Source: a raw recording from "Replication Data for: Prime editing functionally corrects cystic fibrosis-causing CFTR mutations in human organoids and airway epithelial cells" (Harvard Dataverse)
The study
The authors apply prime editing to cystic fibrosis-causing CFTR mutations in human cells, including rectal organoids, and use the forskolin assay to test CFTR function. Forskolin raises cAMP, which activates CFTR channels if they are functional; fluid then enters the organoid lumen.

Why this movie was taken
It is one of many wells deposited as example and training images for the authors' organoid-analysis software, DETECTOR, and was not picked for what it shows. It films living rectal organoids from a cystic fibrosis donor (line 426-CF, CFTR L227R). Whether this well was edited, or treated in any other way, is unknown; wells of one experiment may differ. Single grey panel, apparently low-magnification transmitted light, with no fluorescent marker. One focal plane, so organoids at other depths are blurred. There are 13 frames, about 10 min apart, over about 2 h (spacing inferred from the stated duration; no timestamps). Pixel size is unknown. Forskolin dose and addition time are not recorded; it is normally added at the start. Contrast is fixed and frames are not registered, so drift is possible.

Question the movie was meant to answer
Does the size of the organoids change during the forskolin assay, and if so, by how much, when and in which organoids?

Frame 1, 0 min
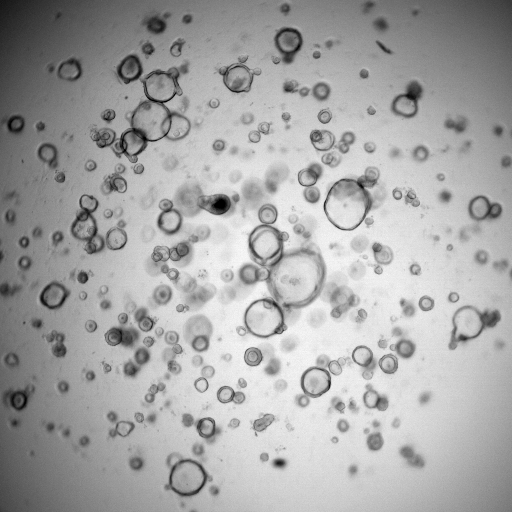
Each rectal organoid is a closed, single-layered epithelium grown from stem cells in gel, normally with its apical membrane facing a central lumen. In a working epithelium, forskolin raises cAMP and protein kinase A opens apical CFTR. Chloride, loaded basally largely by NKCC1, leaves into the lumen, sodium and water follow, and the sealed cyst inflates. Swelling therefore reports CFTR function. L227R is known to impair CFTR severely, probably through misfolding, so unedited organoids should swell little; this well's editing status is unknown.

At the start, the population is very mixed. Several large organoids are already round cysts, with a thin wall stretched around a clear, fluid-filled lumen, while many small ones keep a thick wall around a narrow lumen. A few cysts carry small knobs, which could be crypt-like buds or attached neighbours. One pear-shaped organoid is densely dark, probably packed with shed or dead cells, and loose material lies within the outline of the largest cyst.

The open lumens show that some epithelia have accumulated fluid before this frame. That could reflect restored or residual CFTR activity, but also CFTR-independent secretion or long growth, so one frame cannot decide. The in-focus, thick-walled organoids have the most room to swell; already stretched cysts may respond less.

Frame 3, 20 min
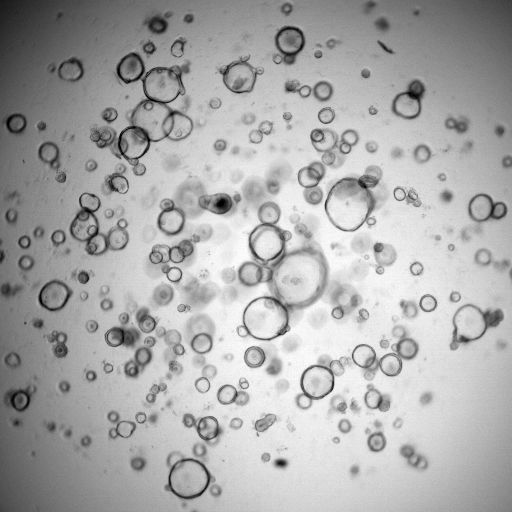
Many epithelia are now secreting fluid into their lumens faster than it escapes, and the sealed cysts inflate. The round cyst just below the largest organoid widens by roughly 8% by 10 min and 15% by 20 min, about a one-third gain in outline area. Several other sharply focused cysts widen by about 10–20%, with walls that look thinner in places, as expected when an existing cell sheet stretches. Such rapid, steady enlargement is too fast for cell division and fits cAMP-driven anion secretion, with sodium and water following.

The response is uneven and tends to fall with starting size: several small cysts widen by about 20%, the large oval cyst by only 4% and the largest organoid barely. Open cysts of intermediate size still respond well. The dense pear-shaped organoid does not enlarge, but its packed core is already paler. Some small outlines sharpen through focus change, so their growth is less certain.

For L227R this is more swelling than expected, suggesting functional CFTR in many organoids, perhaps through correction. Without a control or treatment record, CFTR-independent secretion remains possible.

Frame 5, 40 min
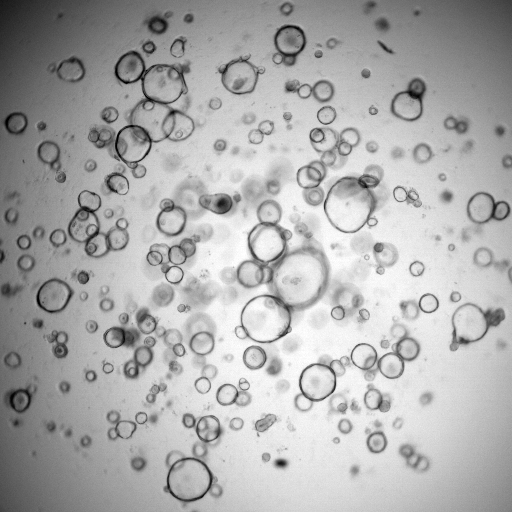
Fluid secretion is continuing, so most sharply focused cysts keep inflating without visible collapse, and their cell layers are evidently still sealed. The round cyst below the largest organoid widens by another 11% or so, about 7% in the first ten minutes and 4% in the next. Its outline area is now about 60% above the start; if it is roughly spherical, its volume has about doubled. A slower gain in width need not mean weaker secretion, because a steady inflow adds less diameter as a sphere grows.

Several other in-focus cysts widen by about 10–15%. A small, thick-walled organoid beneath that cyst also enlarges, so both wall types respond. The large oval cyst gains only about 5%, while the blurred largest organoid and the dense pear-shaped one barely change. They may secrete less, leak more or resist stretching; size alone cannot separate these.

Sustained growth strengthens the case for active ion transport, probably through functional CFTR, but still does not identify the channel.

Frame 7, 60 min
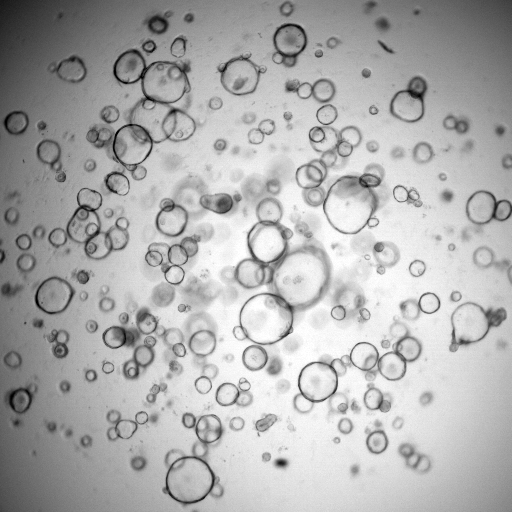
Fluid secretion continues through the first hour, and the sharply focused cysts are still inflating without visible collapse. The round cyst below the largest organoid widens by about 7%, split almost evenly between the two ten-minute steps. Its outline area is now roughly 85% above the start and, if spherical, its volume is about 2.5 times the original. By that estimate each 20 min added a similar volume, so the slower widening probably reflects geometry rather than fading transport.

Several other cysts widen by about 7–10%, including the small thick-walled organoid beneath, whose wall now looks thinner, as stretching would produce. The large oval cyst again gains only about 4–5%, and the blurred largest organoid about 1% at most. In that organoid, two clumps of loose material have separated, consistent with drifting in luminal fluid. The pear-shaped organoid does not enlarge, yet its dense core has become much paler while its outline stays sharp. That makes a focus shift less likely than contents loosening or dispersing inside it, so its interior may be changing without net inflation.

Such sustained net inflow fits functional CFTR, but the channel and editing status remain unproven.

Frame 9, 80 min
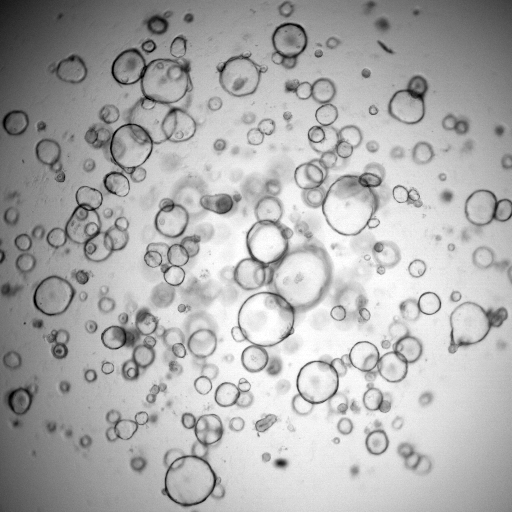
The epithelia are still pumping fluid inward at 80 min, with no clear sign of saturation or rupture. The round cyst below the largest organoid widens by about another 6%, slightly more in the first ten minutes. Its outline area is now roughly double the start and, if spherical, its volume is about three times the original, so each 20 min has still added a similar volume. That is what a fixed number of cells secreting at a steady net rate would produce. Its surface has also about doubled, so each cell probably covers more area by flattening.

Other sharply focused cysts, including the thick-walled organoid beneath, widen by about 4–8%. The large oval cyst gains about 4%, nearly its earlier pace, the blurred largest organoid about 1%, and the pear-shaped one none. Some small, sharply focused cysts also barely change now, so an open lumen and intact outline do not guarantee swelling. Differences in functional CFTR between organoids could explain this, but so could leak or cell health.

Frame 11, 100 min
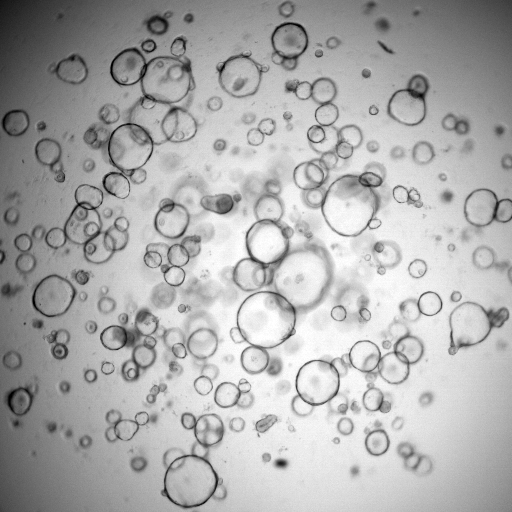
Net fluid secretion continues, and most sharply focused cysts keep stretching as sealed shells, with no general plateau by 100 min. The round cyst below the largest organoid widens by about 5%, roughly half in each ten-minute step. Its outline area is now about 2.3 times the start and, if spherical, its volume is about 3.5 times. Each 20 min has therefore added a similar volume, which suggests that neither wall tension nor back-leak has yet clearly slowed net inflow there.

Several other cysts, including the thick-walled organoid beneath, widen by about 4–7%. The large oval cyst gains only 2–3%; the blurred largest organoid barely changes and the dense pear-shaped one does not.

One small oval organoid, just above the knob-bearing pair of large cysts, had been swelling but shortens by roughly 10% between 90 and 100 min, and its wall darkens slightly. Its lumen stays open, so this is not a collapse. The shortening comes as the expanding wall of the cyst below reaches its lower end, so it may be pushed or tilted by its neighbour; a small leak remains possible. Functional CFTR remains the likeliest driver elsewhere, but unproven.

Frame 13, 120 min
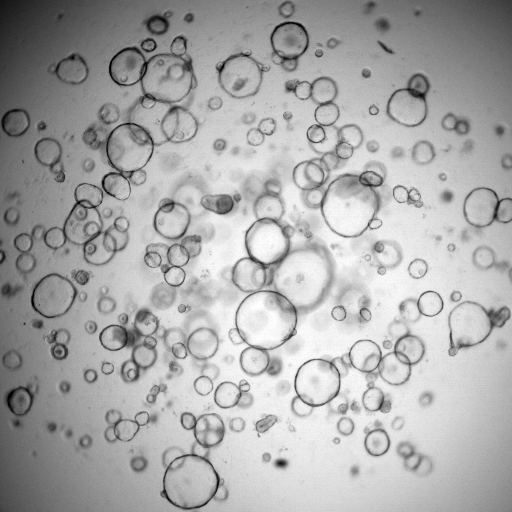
Net secretion is still inflating most sharply focused cysts at two hours, so the epithelia have not reached a general balance between inflow, leak and wall tension. The round cyst below the largest organoid widens by about another 5%, split almost evenly between the two ten-minute steps. Its outline area is now about 2.5 times the start and, if spherical, its volume is about four times, again fitting steady inflow.

Other in-focus cysts, including the thick-walled organoid beneath, widen by about 3–5%. The large oval cyst gains about 2–3%, the blurred largest organoid about 1%, and the dense pear-shaped one none. The small oval organoid that shortened earlier does not regain its length, but it keeps an open lumen while the wall of the swelling cyst below overlaps or presses on its lower end. That fits crowding by a neighbour at least as well as a leak.

Overall, growth was fastest in width early and continued throughout, but varied between organoids. Functional CFTR in many of them, perhaps after correction, is the likeliest explanation; an unstimulated or CFTR-inhibited control would be needed to establish it.

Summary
Each organoid is a sealed epithelial cyst. In this assay, forskolin should raise cAMP and open functional apical CFTR. Chloride enters the lumen, sodium and water follow, and pressure stretches the cell layer.

At 0 min the population was mixed, with thin-walled open cysts beside small thick-walled organoids. By 20 min many were already widening, too fast for cell division. The round cyst below the largest organoid reached about 1.6 times its starting outline area at 40 min, 1.85 times at 60, 2.3 times at 100 and 2.5 times at 120. Its estimated volume roughly quadrupled, at a nearly steady rate, while widening slowed, as expected for steady inflow into a growing sphere. Several walls thinned, and no general collapse or plateau appeared.

The large oval cyst grew less, and the dense pear-shaped organoid did not enlarge. One small oval organoid swelled until about 90 min, then shortened by roughly 10% with its lumen still open, as the wall of the expanding cyst below reached it; crowding explains this at least as well as a leak.

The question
Yes, organoid size changes, and the movie answers this clearly for sharply focused cysts but only partly for the whole well. Most such cysts reach about 2–3 times their starting outline area and a few small ones about 4, with the fastest widening before 40 min and growth continuing to the end. Both open and thick-walled organoids respond, but relative growth falls with starting size. The large oval cyst gains a little over half its area and the blurred largest organoid only 10–20%; the pear-shaped one and some tiny ones change little or not at all. Blur and overlap limit a full count. Two other wells of this experiment swell similarly (median area about 2.4–2.6 times among measured cysts), but their treatment is also unknown, so they are not controls. In another prime-editing study of CF intestinal organoids, unrepaired F508del clones did not respond and few organoids were repaired before selection (PMC8356249). Such widespread swelling would therefore be surprising in an unselected edited culture; a selected corrected line, modulators or residual function of the other allele could explain it. Functional CFTR is likely but its cause unproven.

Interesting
First, the knobs on the multi-knobbed cyst near the top behave differently. One low bump merges into the wall by 40 min and two others come to sit closer to it, perhaps buds unfolding into the stretched sheet or attached neighbours being overtaken. A fourth keeps projecting, with the wall drawn out toward it. I am fairly sure of the shapes, less of the cause; three-dimensional membrane imaging would separate buds from neighbours.

Second, the cyst near the right edge is already teardrop-shaped at 0 min, with its narrow end at a small knob. The knob stays nearly still until about 50 min, then moves outward with the wall by about a sixth of the cyst's final width. It is therefore not firmly anchored; a stiff or thick patch of wall, or an attachment that yields, could keep the point while the rest rounds out. The movement is clear and the mechanism a guess; gel-embedded beads or actin imaging would test it.

Third, the pear-shaped organoid's dense core pales mostly during the first hour and then levels off, without enlargement. Its outline stays sharp, so a focus shift is unlikely to explain it alone. Fluid may be loosening packed dead cells despite no net swelling. I am confident of the paling but not of its cause; z-stacks with a dead-cell dye and a CFTR inhibitor would help.

